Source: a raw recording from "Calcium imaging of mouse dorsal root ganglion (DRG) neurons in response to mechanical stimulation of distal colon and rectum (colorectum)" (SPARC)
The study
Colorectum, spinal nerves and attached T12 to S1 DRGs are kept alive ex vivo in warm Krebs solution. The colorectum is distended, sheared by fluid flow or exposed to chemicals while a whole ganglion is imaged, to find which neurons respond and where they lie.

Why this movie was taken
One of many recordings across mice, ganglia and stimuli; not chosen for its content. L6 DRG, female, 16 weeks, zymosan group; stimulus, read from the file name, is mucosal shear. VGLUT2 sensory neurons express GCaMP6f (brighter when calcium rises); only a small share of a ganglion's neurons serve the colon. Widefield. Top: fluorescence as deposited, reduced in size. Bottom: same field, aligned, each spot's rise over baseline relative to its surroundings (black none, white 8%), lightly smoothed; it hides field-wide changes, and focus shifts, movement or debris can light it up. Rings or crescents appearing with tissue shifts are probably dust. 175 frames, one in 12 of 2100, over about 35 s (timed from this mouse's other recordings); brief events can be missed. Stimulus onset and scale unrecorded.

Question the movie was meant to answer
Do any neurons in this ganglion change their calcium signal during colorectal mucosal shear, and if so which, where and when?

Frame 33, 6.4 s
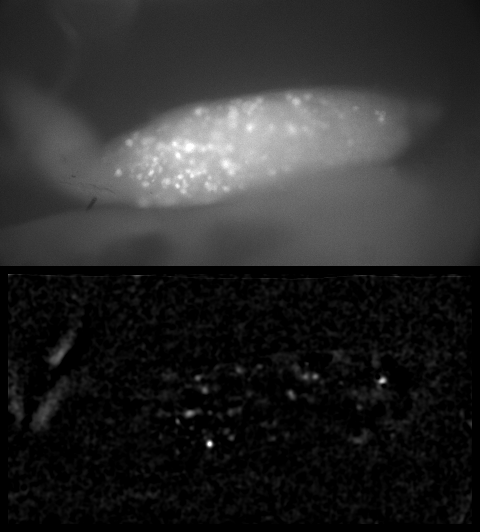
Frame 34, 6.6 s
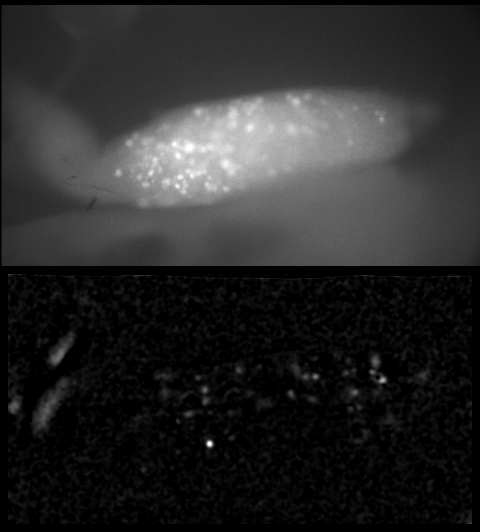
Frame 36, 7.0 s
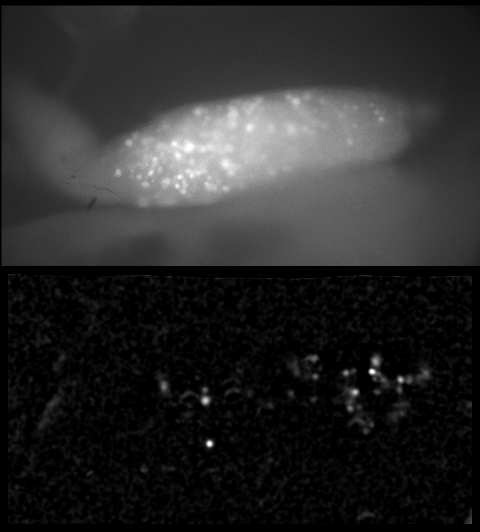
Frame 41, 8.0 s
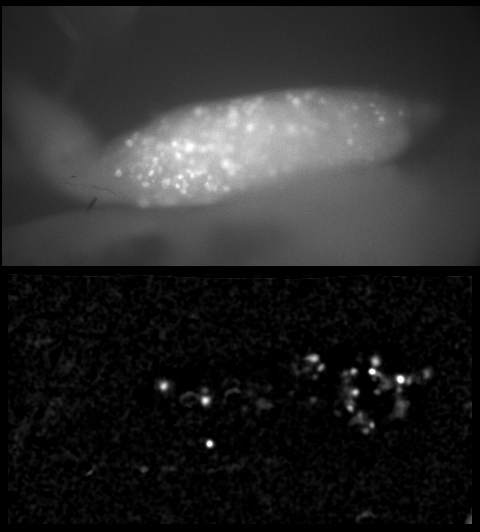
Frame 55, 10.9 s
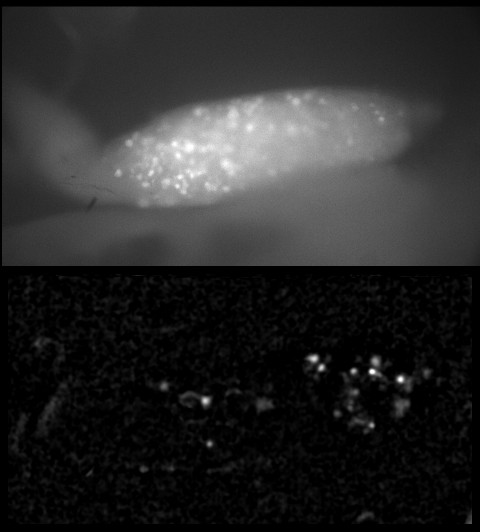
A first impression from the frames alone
Responders cluster at the sparsely bright far end, while the densest and brightest soma group stays almost silent. Seen: from about 6.4 to 8 s roughly a dozen compact somata rise by about 5 to 20%. Most lie in one patch at the far end, where few cells are bright at rest. The dense bright group adds only the edge neuron and the upper-margin neuron, plus spots that behave as positional offsets. Several responders are nearly invisible in the raw image until they fire. Known: only a small share of DRG neurons serve the colon, and somata in a DRG are not usually thought to be tightly sorted by target. Inference: this L6 ganglion may hold a local cluster of colorectal afferents. Alternatively, visceral afferents may simply have low resting GCaMP6f signal and be easier to see where background is low. High resting brightness in the dense group could also hide a modest relative rise.

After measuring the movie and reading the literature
Bowel-responsive neurons crowd one end of ganglion
In one living mouse nerve ganglion, 13 of 22 nerve cells seen responding to flow through the bowel lay in one end that makes up about a quarter of it, but this rests on a single ganglion, was absent in one of four recordings, and looks stronger than it is because haze hides responders elsewhere.

The tests that would settle local clustering, namely another L6 ganglion, retrograde labelling and depth-resolved imaging, could not be run, and one of four recordings of this ganglion went against it.

What is seen: flow along the bowel lining is accompanied by rises in a small set of compact, soma-sized spots. Under a strict rule 10 of 15 lie in the far strip, which holds 26% of the tissue; under a looser rule that recovers left cells, 13 of 22. Sign-flipped controls put at most one detection there. Meanwhile 0 of 43 resting-bright somata in the dense group rose by more than 4 grey levels, with one saturated soma among 77. The first reader's observation therefore stands, although not every responder starts together.

Could processing have made it? The patch is present in raw fluorescence that I re-registered, so the display panel did not create it. Keeping one frame in 12 could drop brief events but should not favour one end (inference). Widefield haze does favour it: injected 13-level transients are found in 34% of left and 81% of far positions. For equal relative rises the bias runs the other way.

Weighted for that sensitivity, and scanning all possible cuts rather than the one chosen by eye, the main-movie excess remains (scan p 0.008-0.038). In Lyr1 distension 11 of 16 strict responders are far (scan p 0.07; 0.005 under the looser rule). Lyr2 shear, 5 of 7, is borderline. Lyr2 distension, 4 of 10, shows none. Pooled over the union of cells, 15 of 25 are far against 44% expected, p=0.075, so the pooled result is not significant, although a coarser weighting gave 0.038. Thirteen of 25 cells recur in at least two recordings, 9 of them far, which argues for real afferents rather than movement.

The bright group's silence and the responders' dimness are close to what chance predicts. If about 3.3% of VGLUT2 neurons serve the colorectum, none among 43 is expected about a quarter of the time. No special low-calcium state of visceral afferents is needed, and none was tested. Two bright cells do pass the strict rule during probable distension.

The nearest paper opened, PMC6513768, from the same laboratory, maps 718 L6 afferents: high-threshold muscular cells cluster caudally and the other classes are widespread. What is left as new is an uneven spread in one zymosan-group ganglion of unknown orientation, which cannot contradict a pooled map. The paper supplied with the dataset maps cells among ganglia, not within one.

Conclusion: real responders; a modest local unevenness is more likely than not (about 55%) and is exaggerated by visibility. A cluster as a property of L6, or of colorectal afferents, is not established, and its cause is untested.

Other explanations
1. Mostly a visibility bias (about 35%). FOR: left transients are found about 2.4 times less often; sensitivity-weighted union p=0.075; one recording lacks the excess. AGAINST: main movie and Lyr1 distension survive weighting; resting-bright somata have equal width at both ends (median sigma 2.92 vs 2.91 px), so the left is not simply out of focus. Deeper hidden left responders remain possible.
2. Movement, focus or dust (under 3% for the cluster). FOR: rings and offsets in the dense group; 12 sign-flipped detections under the looser rule. AGAINST: at most 1 flipped detection at the far end in any of the four recordings; own time courses and recurrence.
3. High resting brightness or saturation hiding rises in the bright group (under 10% for visible somata). AGAINST: 1 of 77 saturated; absolute change nil; injected relative rises are found there at least as often. Very small rises are not excluded.
4. Bright somata damaged or calcium-loaded (about 10%, not exclusive). FOR: silent. AGAINST: (126,249) and (182,140), with high resting contrast, pass the strict rule in distension recordings, though tissue shifts are larger there. Viability untested.
5. Tugging exciting unrelated neurons at that end (about 5%). AGAINST: staggered onsets and varied durations. No direct test.

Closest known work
PMC6513768 (Guo 2019; opened by keyword passages). Same: same laboratory, VGLUT2/GCaMP6f, L6, same stimuli; 718 L6 afferents mapped on a 60-cell grid. Reports high-threshold muscular somata clustered caudally and the mucosal, low-threshold muscular and muscular-mucosal classes widespread; cites La 2011/2016 for no clustering of traced cells. Differs: a single zymosan-group ganglion with shear-responsive cells, many also responding in distension-labelled recordings, crowded at one end of unknown orientation. Left as new: only that single-ganglion unevenness, which a pooled map does not exclude.
PMC7991386 (opened): distribution among ganglia only.
PMC11263295, PMC3819567: openings only; no within-ganglion clustering evident there.

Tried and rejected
- Detector at ratio 1.6: 16-26 sign-flipped false detections in the main movie, not used.
- Uniform-area null (union p=0.0002): rejected because sensitivity differs between ends.
- Fixed x=330 cut: chosen after seeing the patch, so supplemented with an all-cuts scan and mean-position test.
- Lyr1 and Lyr2 as simultaneous planes: the paper describes two-plane recording, but trace lags and correlations are inconsistent (r 0.18-0.58), so unsettled and not counted as independent.
- Other ganglia: inconclusive. Sixth movie refused.
- Could not be run: retrograde labelling, another L6 ganglion, depth.

